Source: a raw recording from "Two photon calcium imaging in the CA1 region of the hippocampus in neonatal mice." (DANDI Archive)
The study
The authors image hippocampal area CA1 by two-photon microscopy in awake, head-fixed mouse pups 5 to 12 days old, in most sessions recording spontaneous movements too. They ask how pyramidal cell and interneuron activity relates to the pup's own movements, and whether this changes with age.

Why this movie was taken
It is one of many spontaneous-activity recordings, not chosen for what it shows, so it may be uneventful. GAD-Cre pup 191205_191210_0, postnatal day 5, lower part of the CA1 pyramidal cell layer; no stimulus. GCaMP6s (grey, brighter when calcium rises) was virally expressed in pyramidal cells and interneurons. The tdTomato channel identifying interneurons is not shown, so the two cannot be told apart by label. One panel, 1 µm per pixel (nominal, enlarged 2x). The clip is an excerpt of a longer recording: 169 frames, 0 to 59.7 s, about 0.36 s apart, each averaging 3 raw frames. Motion-corrected by the authors, edges trimmed, lightly smoothed, fixed contrast; body movements can still shift the focal plane. Recorded twitches: 7.8-8.9, 10.5, 11.3, 30.1-31.8, 40.9-42.5 and 49.1 s; startle: 59.1 s. The movements themselves are not shown.

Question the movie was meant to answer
Which cells change in calcium signal, when and where, and does this have any relation in time to the pup's movements?

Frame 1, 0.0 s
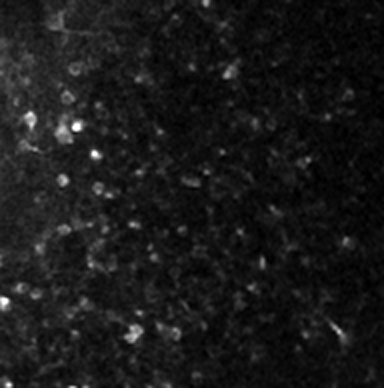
This is the CA1 network of a five-day-old pup, where pyramidal cells and GABAergic interneurons are still wiring together. When a neuron fires, calcium enters through voltage-gated channels and GCaMP6s brightens, then fades over a second or more, so bursts show up better than single spikes. In other work at this age, CA1 is mostly quiet between brief synchronous bursts, many of which follow twitches as sensory feedback from the moving limbs reaches the hippocampus through the entorhinal cortex (in rat pups, PMC10217913). GABA may still excite some cells, and perisomatic inhibition is immature. The recording asks whether these neurons activate around the pup's twitches and startle, or independently of them.

At the start, no twitch has been recorded within the clip, yet many somata stand out across the field from a fine-textured neuropil. Several are rings, because the indicator fills the cytoplasm and is largely excluded from the nucleus, as expected in healthy cells. A few compact somata are much brighter, and a larger angular one sits beside one of them; some cells show a short stretch of neurite. One frame cannot separate high calcium from strong expression or better focus, so the network may be at rest or may still carry calcium from activity before the clip. Shape alone does not identify interneurons.

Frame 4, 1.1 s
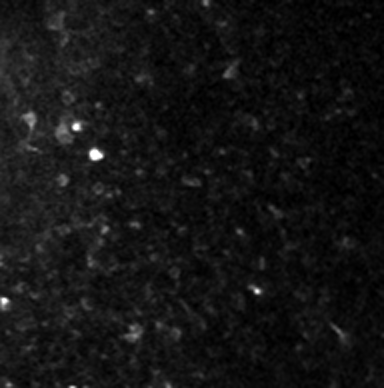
Two neurons fire on their own while much of the surrounding population falls quiet. The compact soma just beyond the bright cell and its angular neighbour brightens sharply by 0.4 s and stays high at 1.1 s. A small soma on the far side of the field also rises by 0.4 s and holds. A rise this fast, followed by a plateau, fits a short burst of spikes loading the cell with calcium, which GCaMP6s releases slowly. No twitch is recorded here, so this activity is not tied to a listed movement.

Meanwhile many ring-shaped somata, and the neuropil around them, dim steadily, while the elongated soma mid-field changes less. About a quarter of the traced cells and processes were bright at 0.0 s, but only about a tenth remain so at 1.1 s. The gradual, widespread but uneven loss suggests indicator decay after a shared activation that preceded the clip, though a slight focus drift could contribute. The opening brightness is therefore probably not a resting baseline but partly the tail of earlier activity.

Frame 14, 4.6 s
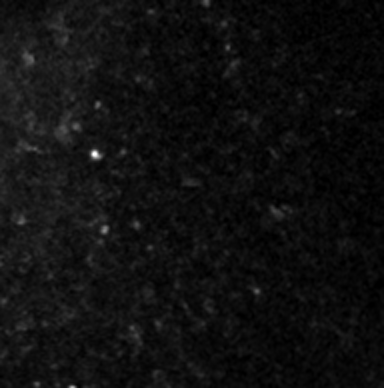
The network settles into a quiet state broken by single cells firing at different times, with no twitch recorded yet. The compact soma beside the angular cell decays over about 2 s, and the small far-side soma also fades, as expected once spiking stops, calcium is pumped out and GCaMP6s releases it. A ring-shaped soma near the field's edge, almost invisible at 2.1 s, is bright by 2.8 s and largely faded by 4.6 s: a fast rise and slower decay that fit a brief burst in one cell. Another soma, well away from it, lights up by 4.6 s. Its neighbours stay quiet, so these look like isolated activations rather than a shared event.

The teardrop soma and many rings keep dimming, whereas the neurite below the teardrop and the elongated mid-field soma change much less. That favours calcium decay over focus drift as the main cause. The brightest soma dims only slowly, perhaps through sustained firing or strong expression.

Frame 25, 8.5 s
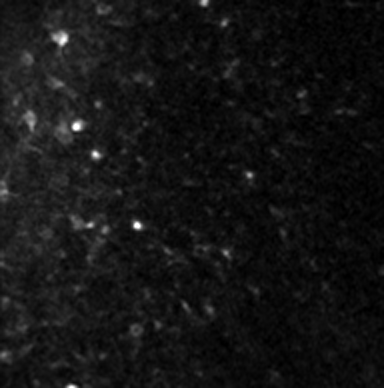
The network moves from scattered single-cell firing toward a loose cluster of activations around the first recorded twitch (7.8-8.9 s). A small group leads it by about two seconds: several separate somata light up between 5.3 and 6.0 s, including one near the field's edge that peaks at 6.0 s and then fades. Another edge soma brightens by 6.4 s, the compact soma beside the angular cell jumps at 6.8-7.1 s, and the teardrop soma, faint at 7.1 s, is bright by 7.5 s, about one frame before the listed onset. The twitch cannot have triggered the earlier of these; the teardrop is too close to onset for certainty. A larger soma near the teardrop rises at 7.8 s and peaks at 8.2 s. By 8.5 s, during the twitch, several more light up, including a distant mid-field soma and a compact one that had stayed dim but visible since 4.6 s.

That last cell was already in focus and its neighbours barely change, so a calcium rise explains it better than movement; newly appearing cells are less certain. The late recruits could reflect sensory feedback from the limbs, but ongoing spontaneous activity is also possible. Most somata remain quiet, so this is sparse recruitment, not a population-wide burst.

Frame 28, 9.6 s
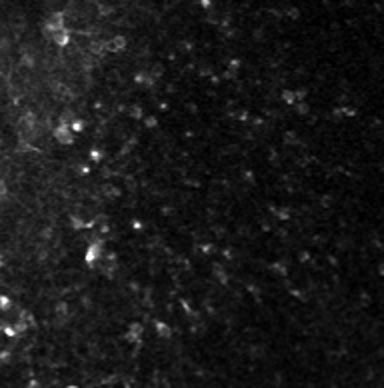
The network now recruits many more neurons, and the sparse cluster becomes a broad activation as the twitch ends. Somata and short processes across the field brighten from 8.9 s, about a second after movement onset. The angular cell brightens early and a small soma nearby lights up with it. A soma with a branching process, faintly outlined at 8.5 s, climbs through 9.6 s, while two somata at the field's edge become bright only by 9.2 and 9.6 s. The teardrop soma and the distant mid-field soma that were active earlier are already fading, so cells take part in a staggered sequence.

This delay fits limb feedback feeding a recurrent CA1 burst, but the cells that led the twitch leave a spontaneous origin open. Part of the change may be focal shift: one bright soma becomes a crescent as another appears beside it. Yet the elongated mid-field soma keeps its shape, and the branching cell's progressive rise in place favours real calcium entry there.

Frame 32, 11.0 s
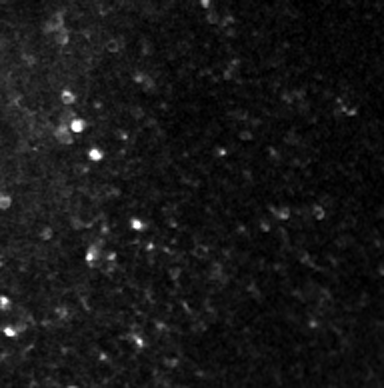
The broad activation winds down while a second, smaller set of neurons fires in staggered fashion. The branching cell dims through 11.0 s, as do the small soma below the compact cells and much of the neuropil, consistent with calcium clearance as shared drive wanes.

A ring-shaped soma near the angular cell, not evident at 9.6 s, is bright by 9.9 s and fading by 11.0 s. The compact soma just beyond the angular cell and another further off rise to a plateau by 10.3 s. All three lead the 10.5 s twitch, so that movement did not trigger them; they may be late members of the previous burst. Another ring sharpens at 10.7 s and a distant one is clearer by 11.0 s, while the compact soma touching the angular cell brightens further. Sensory feedback is possible for these, but there is no matching broad burst yet.

The angular cell barely changes, which argues against focus alone, although some newly outlined rings could reflect a small focal shift.

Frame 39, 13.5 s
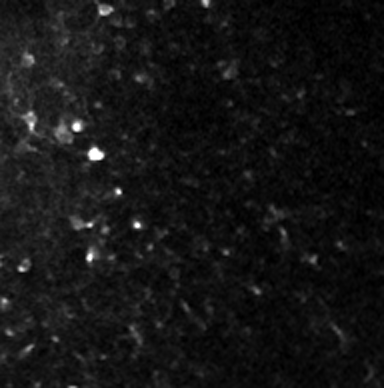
The network activates broadly a second time, 0.8-1.1 s after the onset of the 11.3 s twitch and while the first activation is still decaying. The share of active cells and processes had fallen to about 12% by 11.4 s and climbs back to about 26% by 12.1-12.4 s, as high as after the first twitch, and the neuropil brightens with it, though less than before. A slender neurite, not evident at 11.0 s, leads at 11.4 s, too close to movement onset to order, then fades in place over about 2 s. The soma with a branching process lights up again by 11.7 s and peaks around 12.1-12.8 s, along with a spindle-shaped process elsewhere; a soma with fine processes at the field's edge and many smaller profiles join at 12.1 s.

The delay resembles that after the first twitch, so limb feedback amplified within CA1 is again plausible, although the 10.5 s twitch could have contributed. The activation decays from 12.8 s, while a compact soma at 13.1 s and a multipolar cell at 13.5 s fire late, more likely from recurrent or spontaneous drive. The elongated soma is faint here, so some processes may have entered focus, but the angular cell brightens in place and argues for calcium entry.

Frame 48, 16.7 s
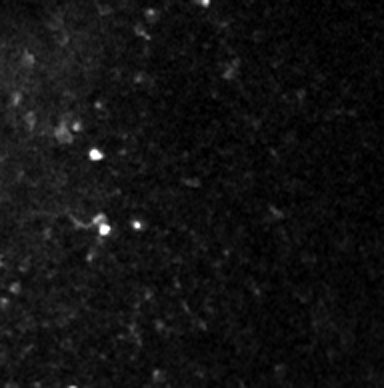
The network drifts back to a quiet state, then three neighbouring neurons fire in sequence about five seconds after the last twitch. Up to 15.6 s, most active cells decay: the compact soma touching the angular cell dims, and the soma with a process on its other side peaks at 14.2 s, then fades. A ring and a compact soma light up by 14.2 s and decline over the next one to two seconds, like the earlier isolated bursts.

A small soma then brightens from 15.6 to 16.3 s as its neurite becomes clearer, suggesting that calcium rises in the process too. A compact cell nearby brightens again by 16.3 s, and the soma touching the first jumps only at 16.7 s. That last cell was already visible, and the angular cell stays steady, favouring calcium entry over focal shift. The cells may share local input or coupling, though coincidence is possible. With no twitch listed, limb feedback is an unlikely trigger.

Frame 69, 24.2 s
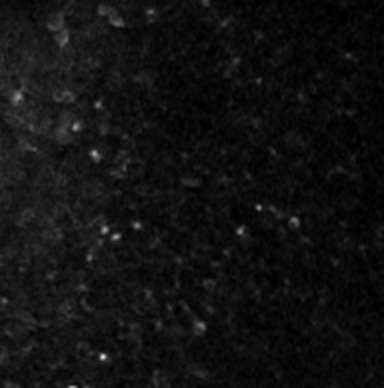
The network stays active without movement: after the three-cell sequence ends, single neurons and two small groups take turns firing. In the trio, the neurite-bearing soma and the separate compact cell fade first. The soma touching the former peaks near 17.4 s and decays smoothly over several seconds, fitting calcium clearance after a strong burst.

A first loose group of somata and processes lights up at 18.5-19.2 s, more than seven seconds after the last twitch and eleven before the next. It includes a ring-shaped soma near the angular cell, which brightens further until 21.7 s and fades by 24.2 s, a slow rise suggesting repeated spiking. A multipolar cell lights up with its processes at 22.7 s and then dims. A second group, with somata across mid-field and at the field's edge, assembles between 23.1 and 23.8 s and is already declining at 24.2 s. Each group is small, about one traced cell in twenty, but with no movement listed both suggest shared spontaneous drive, though focus may contribute.

The brightest soma also fades markedly, so prolonged calcium elevation explains much of its brightness, not expression alone. The angular cell dims too, making it a weaker focus reference than the steadier elongated soma.

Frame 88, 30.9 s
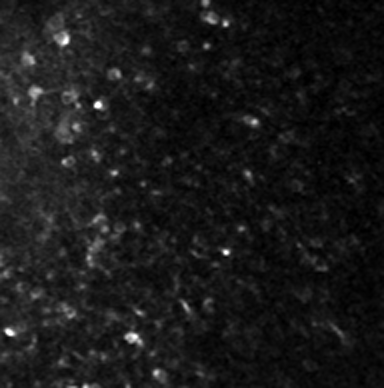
The network falls nearly quiet, then gathers into its broadest activation since the first twitch, around the movement at 30.1-31.8 s. The group active at 24.2 s fades by 27.7 s. Meanwhile, two compact somata fire separately, peaking near 25.2 and 25.9 s before calcium clears, much like the earlier isolated bursts.

Recruitment begins before movement: one soma at the field's edge is bright by 28.8 s, and several distant cells join by 29.9 s, just ahead of onset, including a very bright compact one. The main recruitment follows: the active share is about 7% at onset, 11% at 30.6 s and 28% at 30.9 s, when many somata, short processes and the neuropil brighten together. This again fits limb feedback amplifying a CA1 burst, but the early cells suggest that spontaneous network drive, or a signal linked to the motor command, may start it.

The elongated soma keeps its faint outline and position through onset; it only stands out less because its surroundings brighten. The angular cell also keeps its outline, so a large focal shift is unlikely to account for the recruitment. The compact soma active at 25.9 s brightens again in place, consistent with real calcium entry.

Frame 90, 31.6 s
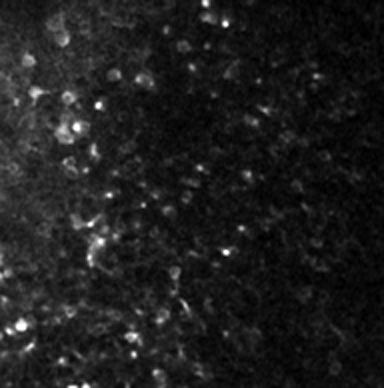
The network builds to the broadest activation of the clip so far, late in the twitch: about 28% of traced cells and processes are active at 30.9 s, 39% at 31.3 s and 42% at 31.6 s, and the neuropil brightens with them. The compact soma touching the angular cell brightens sharply by 31.3 s and remains high, with the angular cell rising beside it. At the field's edge, a soma barely visible at 30.9 s lights up next to a bright neighbour and strengthens by 31.6 s as that neighbour dims, so a few early participants already wane while far more cells join. The steep recruitment 0.8-1.5 s after movement onset fits limb feedback relayed through recurrent CA1 connections, though spontaneous spread would look similar.

The lower part of the curved profile near the trio brightens by 31.3 s and its upper part only by 31.6 s, probably two overlapping cells, or uneven calcium entry along one.

Many small somata appear together, and some may have come slightly into focus, but the elongated soma starts to brighten in its own place and the angular cell and its partner rise in place, so calcium entry is the main cause.

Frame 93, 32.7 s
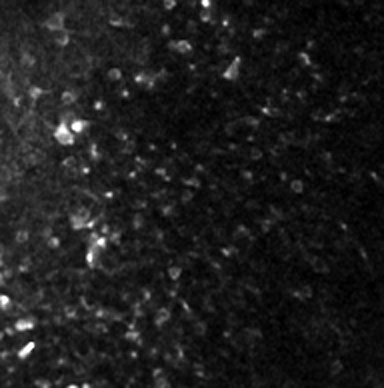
The network's twitch-related burst reaches a plateau as movement ends at 31.8 s. About 43% of traced cells and processes stay active from 31.6 to 32.7 s, the neuropil stays bright, and only at 32.7 s does the total begin to fall. The plateau hides a turnover: several ring-shaped and compact somata that joined early, including the bright mid-field one, dim over about a second as calcium is cleared, and others replace them.

Among the late group, a rod-shaped cell or process near the field's edge jumps by 32.0 s and stays very bright, and a soma at the edge rises through 32.3 s. A triangular soma, barely outlined at 31.6 s, climbs steadily in place to 32.7 s, suggesting repeated spiking. The angular cell also brightens further beside its still-active partner. These cells peak 2 s or more after movement onset, so recurrent activity or a delayed response to continuing limb feedback is more likely than a direct response to onset.

The curved profile near the trio and the triangular soma hold their positions, and the elongated soma keeps brightening in place, arguing against a large focal shift, though some newly sharp faint rings may still reflect a small one.

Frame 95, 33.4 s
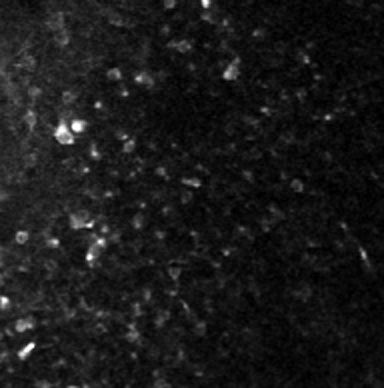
The network's burst now collapses, from about 43% of traced cells active at 32.7 s to about 32% at 33.4 s, 1.6 s after the twitch ended, while a few single cells fire late. The neuropil and many small somata dim, including those at the field's edge, as calcium is cleared. The curved profile fades along its length, but the angular cell and its partner stay bright, suggesting longer firing or slower clearance in these two.

Against this decline, a ring-shaped soma near the edge, already faintly outlined at 32.7 s, brightens stepwise in place. A slender neurite on the far side jumps by 33.0 s and holds, and a soma to one side of the angular pair emerges at 33.0 s and strengthens. At about 3 s after movement onset, these fit renewed spontaneous firing better than direct limb feedback.

The elongated mid-field soma reaches its brightest so far after climbing in place since 31.3 s, so it too is probably gaining calcium late rather than returning to focus. The thin tip of the triangular soma fades while its body stays bright, as expected if calcium clears faster from a fine process, with its high surface for its volume, than from the soma.

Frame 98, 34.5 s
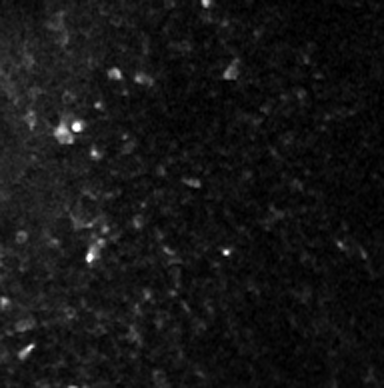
The network returns to sparse, single-cell firing 2-3 s after the twitch ended, while the shared burst keeps decaying. The neuropil, the rod-shaped cell, the triangular soma and the angular cell all dim by 34.5 s, as calcium is cleared. The ring near the edge also fades in place, completing the rise and decay expected of a brief burst. The angular cell's partner dims only slightly, so it probably fired longer or later.

Two cells fire against this decline. A soma some 80 µm from the angular cell, which had taken part in the burst and faded, jumps to a higher peak at 33.8 s and begins fading by 34.5 s; a small mid-field soma, faint until 34.1 s, is suddenly bright at 34.5 s. Both were already visible and light up alone, which fits spontaneous firing better than limb feedback or focal shift.

The upper part of the curved profile keeps fading while the lower part brightens again. The lower part also fired strongly by itself after the first twitch, so these are more likely two neighbouring cells than one unevenly filled process. On the far side, the slender neurite fades as a neighbouring segment brightens, possibly a second process.

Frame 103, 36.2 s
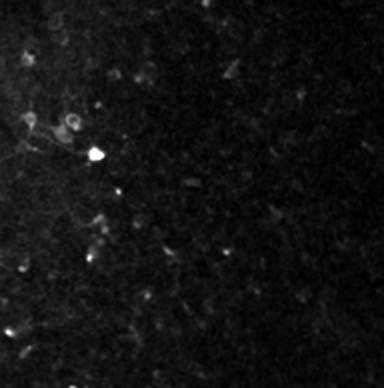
A small group of neighbouring neurons now fires in a staggered sequence, more than 3 s after the twitch ended, while the rest of the network keeps quieting. The teardrop soma and the neurite below it brighten together at 35.2 s, as does a soma further along the field's edge. The compact soma beyond the angular pair, which had stayed at a low, nearly steady level through the whole burst, starts to rise at 35.2 s and is intensely bright from 35.5 s. A fine process leading toward it also emerges, probably its own neurite carrying calcium. It therefore fires 5 s after movement onset, once most of the network has fallen quiet, and the display saturates, so its true peak is unknown. A small soma further on follows at 35.9 s.

The angular cell and its partner decay as calcium is cleared, then a ring-shaped soma abruptly lights up against the partner at 36.2 s, probably a separate overlapping cell. Shared local input or coupling could link these neurons. With no movement listed, spontaneous drive is likelier than limb feedback; the angular cell holds its position, so a large focal shift is unlikely.

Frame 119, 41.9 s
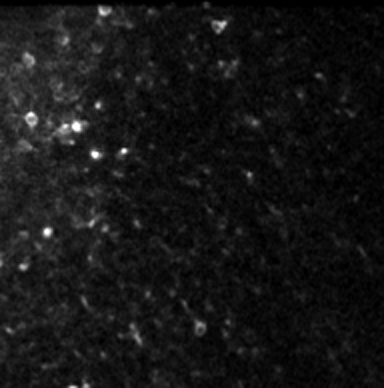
The network quiets for almost 5 s, then activates broadly within about a second of the onset of the 40.9 s twitch. First, the intensely bright compact soma shrinks to a dimmer core over several seconds, consistent with slow calcium clearance after a strong burst. The ring against the angular cell's partner peaks near 37 s and fades by 40.9 s. A few cells fire alone: a triangular soma at 37.3 s and a mid-field soma at 39.1 s. A small local group follows: one cell fires strongly from 39.4 s, and two neighbours, one a slender process, join at 40.2-40.5 s. All three precede the twitch and fade as it begins, so they show spontaneous firing rather than feedback.

At 40.9 s a small soma above the angular pair has newly brightened, too close to onset to order. Recruitment then spreads from 41.6 s, and by 41.9 s about a fifth of the traced cells are active, including the teardrop soma. As the local group was already waning, limb feedback gains support, though spontaneous drive remains possible.

Tissue displacement exposes an uncovered edge strip from 41.2 s and blurs the elongated soma, so some newly visible cells may have moved into focus. But the compact partner of the angular cell brightens in its usual place, and the brighter neuropil suggests shared calcium entry.

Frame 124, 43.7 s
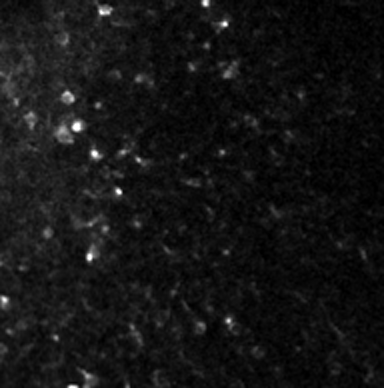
The twitch-related activation peaks at 42.3 s, 1.4 s after onset, with about 28% of traced cells and processes active, and then gives way to a staggered series of single-cell firings as the movement ends at 42.5 s. A ring-shaped soma above the angular cell emerges at 42.3 s, peaks at 42.6-43.0 s and is fading at 43.7 s, while a soma at the field's edge rises from 42.6 s. These cells are active during the later part of the twitch or just after it, which fits limb feedback relayed through CA1.

Later recruits follow: a small compact soma lights up at 43.0 s and strengthens, and a cell at the lower end of the curved profile, faint until then, jumps at 43.4 s while the upper part stays dim. Continuing recurrent or spontaneous firing could explain these equally well. Meanwhile a compact soma near the curved profile and the neuropil dim as calcium is cleared, and the active share falls to about 16% by 43.7 s.

By 42.3 s the uncovered edge strip has gone and the angular and elongated cells regain their outlines, so focal shift is less likely for the later changes. The compact soma beside the angular cell stays bright after this recovery, so displacement alone does not explain it.

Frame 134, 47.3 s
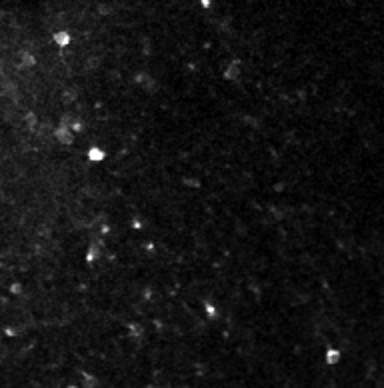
The network keeps quieting after the twitch that ended at 42.5 s, while single neurons fire in turn, and several cells light up together at about 47 s. The ring above the angular cell and the compact soma beside it fade, as does most of the neuropil, as calcium is cleared.

Against this, the compact soma beyond the angular pair brightens strongly by 44.4 s and stays intense through 47.3 s. It behaved similarly after 10.3 and 35.5 s, so it probably tends to fire prolonged bursts, although display saturation may hide its early decay. An edge soma peaks near 45.1-45.5 s and fades, and another cell rises from 45.8 s.

At 46.9 s a previously faint ring near the field's edge brightens abruptly along with a short process, a distant ring jumps in the same frame, and small mid-field somata follow by 47.3 s. These cells lead the next twitch (49.1 s) by about 2 s, favouring spontaneous drive over limb feedback. The angular and elongated cells hold their outlines, so a large focal shift is unlikely.

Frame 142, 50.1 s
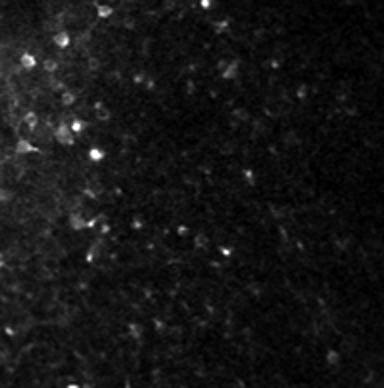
The network activates broadly again within about a second of the brief 49.1 s twitch, after most of the 47.3 s group has decayed. The distant ring and a small mid-field soma dim by 49.0 s as calcium is cleared. Two cells rise before movement: the ring above the angular cell from 47.6 s, and an edge soma that climbs steadily from 48.3 s. The twitch cannot have started their firing, so spontaneous drive is likelier.

By 49.8 s the compact soma touching the angular cell jumps and a triangular soma with a process appears. At 50.1 s both are brighter, and many rings, somata and short processes join. This delay matches the activation after the 7.8 and 40.9 s twitches, strengthening the case for limb feedback recruiting CA1, perhaps amplified by recurrent excitation.

The elongated soma is lost by 49.8 s, so some rings may have entered focus. The angular cell's partner brightens in place, making calcium entry likelier there.

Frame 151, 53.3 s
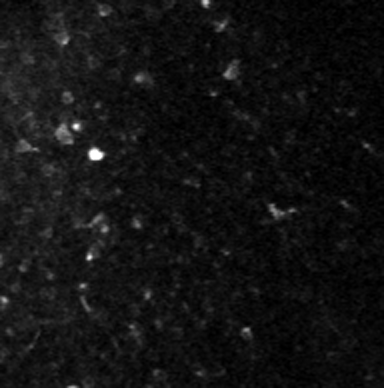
The twitch-related activation holds at its peak until 51.2 s, 2 s after the twitch, with about a fifth of traced cells active, and then ends as a network event, while a few neurons fire late. The triangular soma dims after a peak at 50.5 s, but the ring above the angular cell and the compact soma touching it are brightest near 51.2-51.5 s. From 51.5 s many rings and edge somata fade, and by 53.3 s fewer than a tenth of cells remain active.

The compact soma beyond the angular pair, still bright at 50.1 s, expands at 51.5-51.9 s and stays intense, probably a fresh burst loading an already saturated signal. It has now surged about 2.5-5 s after the onset of four twitches (7.8, 30.1, 40.9 and 49.1 s), each time as the shared activation was at or past its peak. It also surged at 0.4 s, as the opening activity decayed, so it may follow population bursts rather than movement itself.

A branched cell or process on the far side builds from 51.2 s to strong by 52.2 s and holds, while a slender neurite emerges at about 52.2 s and strengthens. These fit spontaneous or recurrent firing better than direct limb feedback. The elongated soma regains its outline meanwhile, so refocusing could contribute to newly visible processes.

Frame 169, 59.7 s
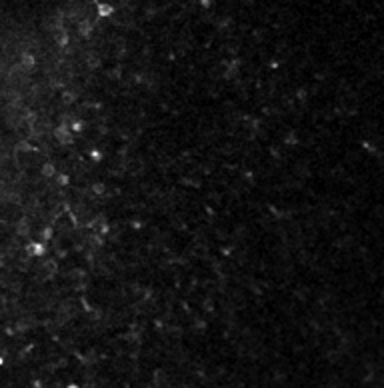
The network quiets again, then single neurons fire in turn before the 59.1 s startle. The angular cell and the far-side branched profile dim, and the intense compact soma shrinks slowly to a small core, consistent with prolonged calcium clearance. Brief activations appear at 54.4 s in two somata and at 56.5 s in two neighbours near the edge.

Between 56.9 and 57.6 s a looser group forms, raising the active share from about 4% to 9%: a ring below the compact soma and a small soma further on brighten, then fade as another ring and a very bright ring-shaped cell light up by 58.6 s. All precede the startle, by about 2 s for the main group, so its feedback cannot have triggered them; spontaneous drive is likelier. Some faint rings may have come into focus, but the angular cell holds its position.

At 59.7 s, 0.6 s after the startle, the compact soma touching the angular cell and an edge soma with processes have brightened, possibly early feedback recruits. No broad burst has developed, but earlier ones took about a second, so the clip ends too soon to judge the startle response.

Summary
The CA1 network of this five-day-old pup alternates between sparse single-cell firing and brief, loosely synchronous activations. Spiking admits calcium and brightens GCaMP6s within a frame or two; clearance then takes one to several seconds. The clip opens on what is probably the tail of earlier activity, which decays by about 4 s. A few cells fire from 5.3 s, and many join at 8.5-9.6 s, within about a second of the first twitch's onset. A second broad activation follows the 11.3 s twitch (12.1-12.4 s), before the first has cleared. Between movements, neurons fire singly, in a neighbouring trio (15.6-16.7 s) or in small loose groups (18.5-19.2, 23.1-23.8, 46.9-47.3 and 56.9-57.6 s). Broad activations recur around 30.9-32.7, 41.9-42.6 and 50.1-51.2 s; the one at 32 s is the largest, with over 40% of traced cells and processes active against 20-28% in the others. Each is followed by decay and late single-cell bursts lasting several seconds. Limb feedback amplified by recurrent excitation could explain the delayed recruitment, but spontaneous drive clearly operates too. By 59.7 s the network is mostly quiet, with a few cells bright just after the startle.

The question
The movie answers this partly. Calcium rises in scattered somata and processes throughout, but all five broad activations whose onset is seen begin 0.5-1.0 s after a twitch starts (7.8, 11.3, 30.1, 40.9 and 49.1 s); the 10.5 s twitch is too close to its neighbours to judge. Recruitment just after the twitches is about four times that at times shifted along the clip, and fewer than 1% of shifts match it. Two other recordings at this age, one from the same pup, also show more recruitment after movements than at shifted times, although one of their broad activations began before its twitch. Here too, some cells rise before movement (5.3-7.5, 28.8-29.9, 39.4-40.5 and 46.9-48.3 s), and small groups form without any twitch. The temporal link is therefore real but not exclusive, and it does not prove cause. Displacement or focal shift may inflate the count at 12, 41.2-41.9 and 49.8-50.1 s; at 30.9-33 s reference cells keep their outlines and brighten in place. The startle comes too late to judge, and cell types cannot be separated.

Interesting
1. The compact soma beyond the angular pair surges for seconds after four twitch-related activations (from 10.3, 35.2, 44.4 and 51.5 s) and once as the opening activity decays (0.4 s), each time when the shared activation is at or past its peak. It may be a cell type with delayed, prolonged bursting, perhaps released as others fall quiet, or one with slow calcium clearance. Confidence is good for the repeated long events, moderate for the link to bursts. The tdTomato channel, unsaturated traces and shuffled burst times across the full recording would test this.

2. The delay to broad recruitment is similar each time (0.5-1.0 s), even for the 11.3 s twitch, which came while the previous burst was still decaying, so there is no sign of a long refractory period. In anaesthetised rat pups, limb stimulation evokes a hippocampal early sharp wave after about 0.19 s (PMC10217913). The longer delay here could reflect slow indicator and frame rate, gradual recurrent recruitment, or the length of the twitch. Confidence is moderate for the delay, low for its cause; field potentials with muscle recordings during imaging would tell.

3. The curved profile brightens and fades unevenly along its length (31.3-34.5 s). Its lower part also fires strongly while the upper part stays dim (9.2-10.3 and 43.4-46.2 s), so two overlapping cells are likelier than local dendritic calcium entry; confidence is moderate. Sparse labelling with fast volumetric imaging would distinguish them.

